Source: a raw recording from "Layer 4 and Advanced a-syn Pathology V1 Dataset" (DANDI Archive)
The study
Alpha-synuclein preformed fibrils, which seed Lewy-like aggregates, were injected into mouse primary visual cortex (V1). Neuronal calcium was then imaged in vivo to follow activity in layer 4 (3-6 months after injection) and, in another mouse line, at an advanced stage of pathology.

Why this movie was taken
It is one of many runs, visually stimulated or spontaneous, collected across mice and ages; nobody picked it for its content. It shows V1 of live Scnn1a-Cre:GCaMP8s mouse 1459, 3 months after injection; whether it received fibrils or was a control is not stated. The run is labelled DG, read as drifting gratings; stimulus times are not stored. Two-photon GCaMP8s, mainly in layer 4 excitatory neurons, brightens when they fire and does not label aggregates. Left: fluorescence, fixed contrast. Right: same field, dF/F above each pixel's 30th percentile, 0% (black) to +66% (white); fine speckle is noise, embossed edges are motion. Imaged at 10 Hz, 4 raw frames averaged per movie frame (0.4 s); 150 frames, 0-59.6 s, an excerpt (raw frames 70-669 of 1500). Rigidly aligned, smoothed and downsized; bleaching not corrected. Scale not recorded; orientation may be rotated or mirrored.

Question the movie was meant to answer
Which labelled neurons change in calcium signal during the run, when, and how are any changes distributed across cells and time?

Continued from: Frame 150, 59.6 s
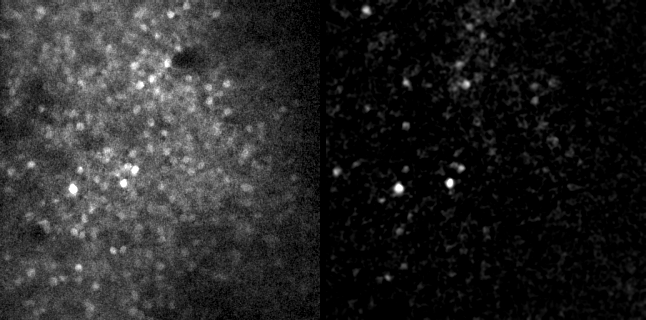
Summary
Layer 4 excitatory neurons receive visual thalamic input, amplify it through recurrent excitation and are restrained by inhibition; GCaMP8s reports their spiking as calcium rises. In this movie a sparse set of neurons is active at any time, and its membership keeps changing. Scattered cells active at 0-2 s fade by 3.2 s, and others follow at 4.8 s. Activity then passes between small sets, including a burst near the vessel at 15.2-17.2 s and a large soma elevated from about 11 to 23 s. The quietest stretch, 24.4-28.0 s, ends as separate neurons come on one after another between 28.0 and 28.8 s. A larger second wave follows at 30.8-31.2 s and another mix by 33.6 s. After a brief lull around 43.4 s, a central and an edge neuron switch on at 44.4-44.8 s; the central one stays active to 57.6 s, two neighbours join late, and the large soma returns at 58.8-59.6 s. The whole field also brightens and dims by up to about 12%, in proportion everywhere and with fine structure intact, so these swings are mostly not focal movement; they may be shared neuropil signal or changes in light level.

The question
Largely answered for which cells and when. Relative to their surroundings, about ten labelled sites are active at once (range roughly 2-17), and about 65 reach a strong signal at some time, in episodes from about a second to over fifteen. The frames at 19.2, 33.6, 45.2 and 59.6 s show different active sets, with several returning cells. No fixed patch or travelling wave is evident. Clusters of onsets are no larger than expected if each cell's timing is shifted at random, so clear population synchrony is not shown, though events of only a few cells would be missed. Unlabelled or dim neurons are not counted. Motion is worst at 19.2, 41.6 and 42.8 s. Cause, orientation tuning and any effect of alpha-synuclein cannot be determined.

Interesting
First, two well-separated neurons elevated at 0.0 s, one central and one near an edge, are the same two that switch on at 44.4-44.8 s, and both are strong again at 53.6 s. They could share a stimulus preference or belong to a recurring ensemble, but their correlation (0.52) is matched by about a quarter of random time shifts, so chance is a fair explanation. Stimulus times and all 1500 raw frames would test this.

Second, the quiet stretch is followed by staggered recruitment and a larger wave about 2 s later. This could reflect grating onset and offset, an arousal change or rebound from inhibition. Confidence is good for the sequence, low for its cause. Field-wide dimming exaggerates the lull's end, and a spontaneous run from this mouse a month later shows swings of the same size, so such dimming need not mean a grating was withdrawn. Stimulus logs, pupil and running records would separate the causes.

Third, a few neurons stay elevated for many seconds, notably the large soma, the lower-corner neuron (28.8-37.6 s), an upper neuron (28.4 to about 44 s) and the central soma (44.4-57.6 s). Continued spiking is likely, but slow calcium clearance, possibly from high indicator expression or poor cell health, is an alternative. Faster imaging with targeted electrical recording would distinguish them; known treatment and aggregate labelling could test any link to pathology.

